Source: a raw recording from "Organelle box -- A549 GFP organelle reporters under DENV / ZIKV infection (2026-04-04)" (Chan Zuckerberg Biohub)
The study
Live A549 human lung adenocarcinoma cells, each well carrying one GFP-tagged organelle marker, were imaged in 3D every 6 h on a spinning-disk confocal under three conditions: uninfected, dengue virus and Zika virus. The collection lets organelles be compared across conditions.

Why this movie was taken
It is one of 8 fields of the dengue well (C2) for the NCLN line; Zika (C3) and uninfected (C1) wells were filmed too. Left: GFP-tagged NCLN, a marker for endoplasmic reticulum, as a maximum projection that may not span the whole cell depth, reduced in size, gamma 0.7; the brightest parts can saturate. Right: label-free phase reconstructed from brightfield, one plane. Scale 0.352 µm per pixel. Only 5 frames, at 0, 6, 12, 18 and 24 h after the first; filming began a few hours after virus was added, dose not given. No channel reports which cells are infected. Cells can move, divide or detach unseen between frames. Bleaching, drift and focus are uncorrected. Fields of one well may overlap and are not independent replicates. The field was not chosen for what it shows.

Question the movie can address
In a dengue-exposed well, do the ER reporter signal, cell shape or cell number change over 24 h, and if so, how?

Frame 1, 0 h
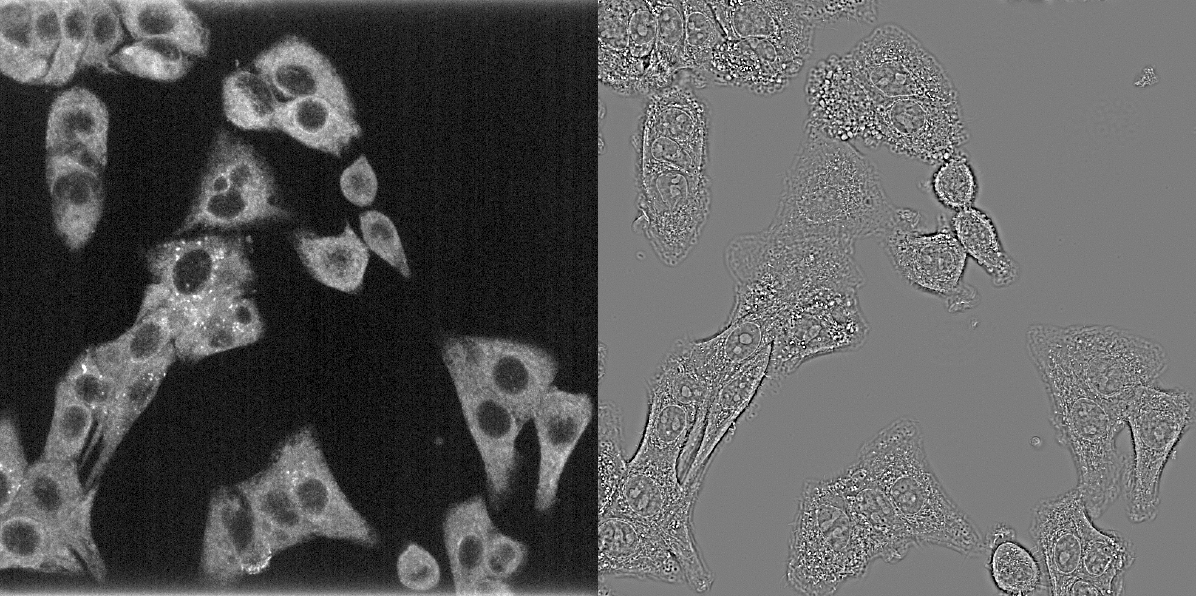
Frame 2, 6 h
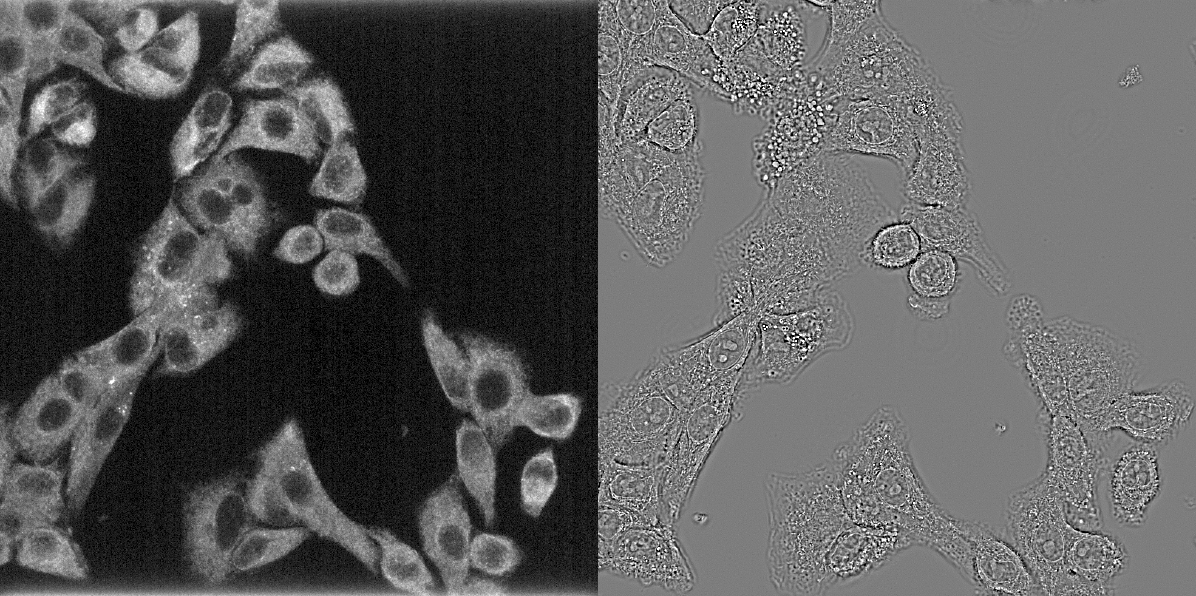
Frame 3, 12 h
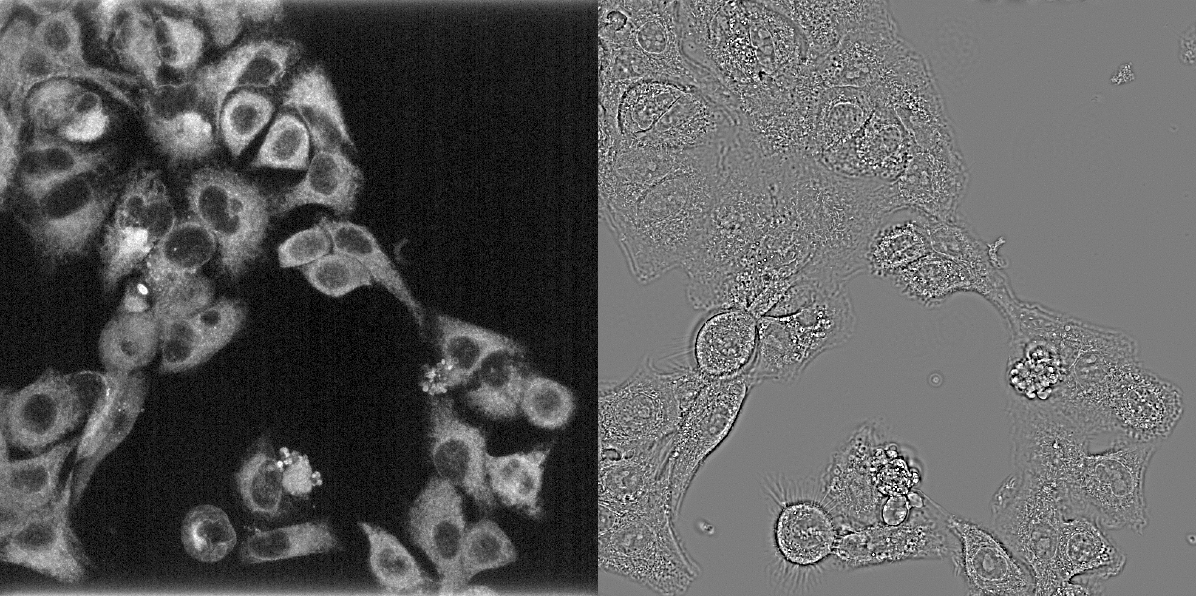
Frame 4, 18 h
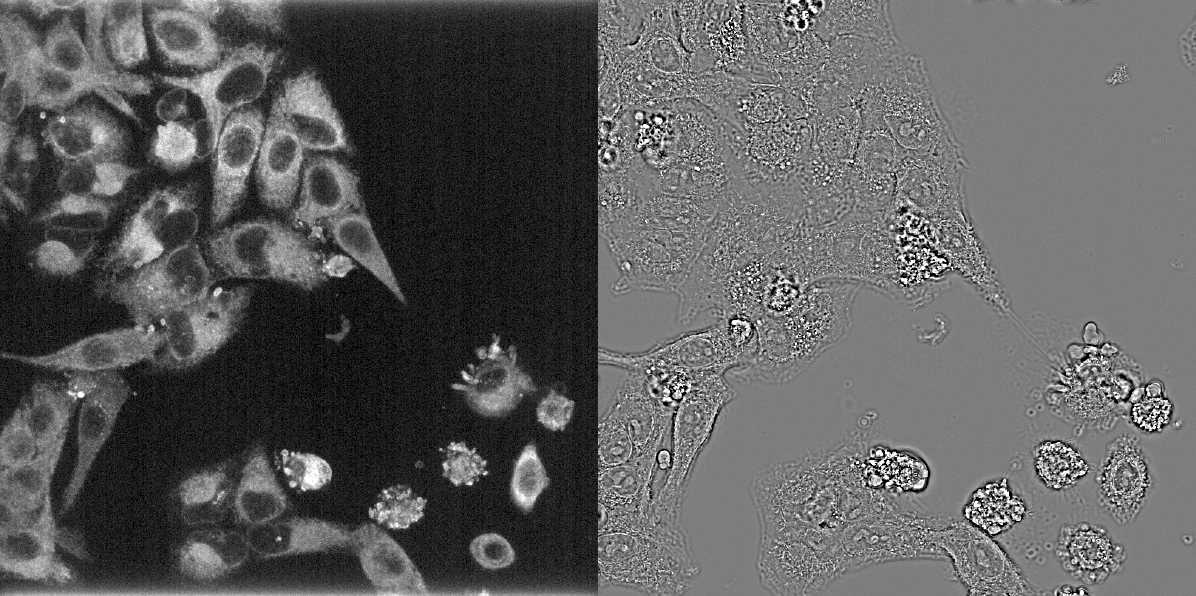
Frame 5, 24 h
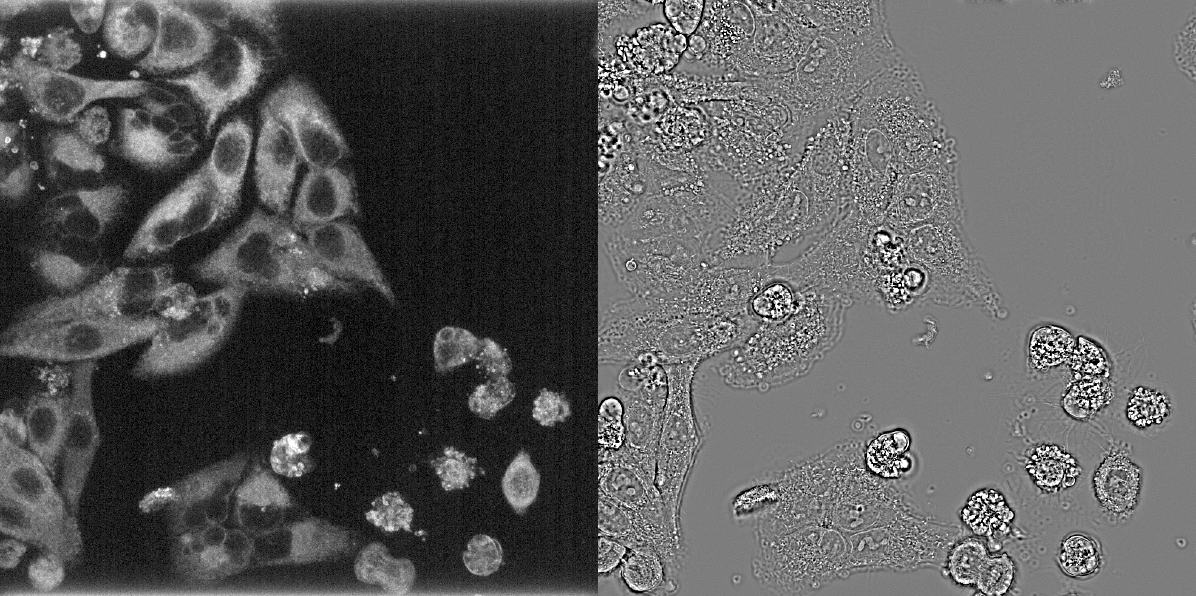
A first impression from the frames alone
A condensed ER mass precedes a cluster of separate ER-rimmed dark compartments, as if nucleus or vacuole were subdividing in interphase. Frames: a cell at nearly the same place goes from a blurred NCLN mass beside a broad dark area (12 h), to a very dense mass flanked by two or three thin-rimmed circles (18 h), to a less dense mass beside about six rimmed compartments (24 h). Several cells show smaller versions, and the earlier notes found no six-part cluster in three uninfected fields. Known: perinuclear ER gathering occurs in flavivirus infection, and ER and nuclear envelope are continuous. Inference: the ER mass may lobulate the nucleus mechanically, the cell may have left a failed mitosis with micronuclei, or swollen vacuoles may be wrapped by ER. Identity across 6 h gaps is likely, not proven, and one plane of phase does not show nucleoli in the small compartments.

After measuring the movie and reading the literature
Dense ER mass beside multi-compartment cluster, dengue well
In one cell of a dengue-exposed well a dense lump of endoplasmic reticulum lies beside about six small membrane-rimmed compartments at 24 h, but with no DNA or infection label and 6 h gaps the film cannot show that the compartments are nuclear, that the lump came first, or that the virus caused them.

What cannot be tested comes first: no DNA, lamin or infection label, no 3D, and 6 h gaps. My automatic frequency test found only three of the six visible compartments and reported as many or more clusters in uninfected fields, so no frequency is claimed.

What is seen: a compact NCLN mass at nearly the same place in 3 of 3 frames from 12 to 24 h, about 2.3 times the field median and barely saturated. In that 1 cell, about six thin-rimmed dark compartments lie beside the mass at 24 h; 5 of 6 are closed pools of 9-33 µm2. No other cell that I saw in six movies has such a cluster. Smaller clusters appear by eye in the lower island and in one other dengue field.

The claimed order is not shown. The 12 h dark area is blurred. One cell has several compartments at 0 and 6 h without a mass, and a DENV_4 group has masses and partitions together by 6-12 h. The mass does not thin at 24 h beyond the fall of the field median.

The link to infection is suggestive only for bright ER. At 24 h 4 of 4 infected fields exceed 2 of 2 uninfected (1.8-4.9% against 0.3-0.9% of cell area), but one uninfected field exceeds 3 of 4 infected fields at 6 h and overlaps at 12 and 18 h. Only 1 of 7 hits in the main movie at 24 h is the target mass. Each condition is one well.

The mass fits known flavivirus biology: perinuclear ER concentration in Zika and dengue, one-sided replication vesicles in A549 and, nearest, bean-shaped nuclei beside the Zika viroplasm. Only several separate compartments beside such a mass would be new.

I lean to nuclear lobes or micronuclei that were already there or followed a faulty mitosis. One rounded cell with retraction fibres stands at 12 h in the island that later shows clusters, and published work gives a route. Against this, that island looks less divided at 18 h than at 24 h, and nucleoli are not seen in the small compartments. Vacuoles remain possible. The maximum projection could itself have produced the cluster by stacking two or more cells or by hiding bridges between lobes of one nucleus; summed areas (110 to 329 µm2 against 83-163 µm2 per nucleus) do not exclude either.

Deciding test: DNA and lamin labels in 3D every 10-15 min, then viral staining. The archive's full volumes would first check overlap.

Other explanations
1. Nucleus lobulated or subdivided in interphase by the ER mass, about 15%. For: compartments abut the mass; indented nuclei lie beside masses; bean-shaped nuclei beside Zika viroplasms are published; lower island looks more divided at 24 than 18 h. Against: several cells with a mass keep one indented nucleus; one cell is multi-part without a mass; order not shown; a projection hides connections between lobes.
2. Overlap of two or more cells in the projection, about 20%. For: crowded; a neighbour's thin extension reaches the top of the cluster at 24 h; the 18 h circles may belong to separate cells; watershed total exceeds one nucleus. Against: contiguous compartments share rims around one mass; smaller clusters occur in the sparser lower island.
3. Swollen ER-rimmed vacuoles, about 20%. For: no nucleoli seen; interiors (43-60) are dimmer than two neighbour nuclei at 24 h (73-76). Against: other nuclei at 12-18 h are 46-51, so brightness does not discriminate; no separate whole nucleus is visible in that cell.
4. Clipping or display artefact, under 2%.

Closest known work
Nearest: PMC8699624 (opened at one passage): Zika viroplasm, an ER reorganisation, in 79% of infected cells at the later time, with the nucleus typically distorted into a concave bean shape beside it. Same: compact ER body deforming the nucleus. Left as new: only a cluster of several separate rimmed compartments beside such a mass, seen in 1 cell; my search words for micronuclei, multinucleate and lobed nuclei returned nothing else in that paper.
PMC10754076 (opened at passages): ER concentrated in perinuclear main replication compartments of 50-300 µm2, live in HeLa with Zika, similar for dengue. Passages read report no nuclear pieces.
PMC13288479 (opened at passages): West Nile and Zika replication vesicles cluster on one side of the nucleus in A549.
PMC13517270 (opened at passages): Zika NS3 alone builds an ER compartment beside the nucleus.
PMC5303270 (opened at passages): Zika and dengue-2 raise centriolar foci and disturb spindles in HeLa; Zika gives multipolar spindles.
PMC5180086 (opened at passages): Zika causes lagging chromosomes and micronuclei in live neural progenitors.
PMC9640912 (opened at passages): live ER reporter, ER signal rises in dengue infection.
PMC8371933 (abstract opening only): links ER stress to micronuclei clusters in cancer cells.

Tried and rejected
Bright-mass detector excluding phase-bright bodies: too strict, missed masses seen by eye. Repeated without exclusion: finds the target mass in 3 of 3 frames but also dying cells, ordinary bright cytoplasm and uninfected cells. Automatic compartment clusters: found 3 of 6 in the target cell and gave 4 and 7 'clusters' in the two uninfected fields at 24 h against 3 in the main movie; came out against the claim but fails its positive control, so uninformative. Threshold flood: 1 of 6 seeds at 24 h and 2 of 3 at 18 h leak; its background noise figure was contaminated by cells and is unused. Watershed areas overestimate. Label-hidden tiles at 18 h viewed before the key: compact masses appeared mainly in dengue and Zika tiles with one small bright patch in an uninfected tile; no score was recorded and density gives the condition away, so not evidence of frequency. Only 2 of 3 listed uninfected fields were opened. A shared projection error is possible: all fluorescence is a maximum projection, reduced in size.

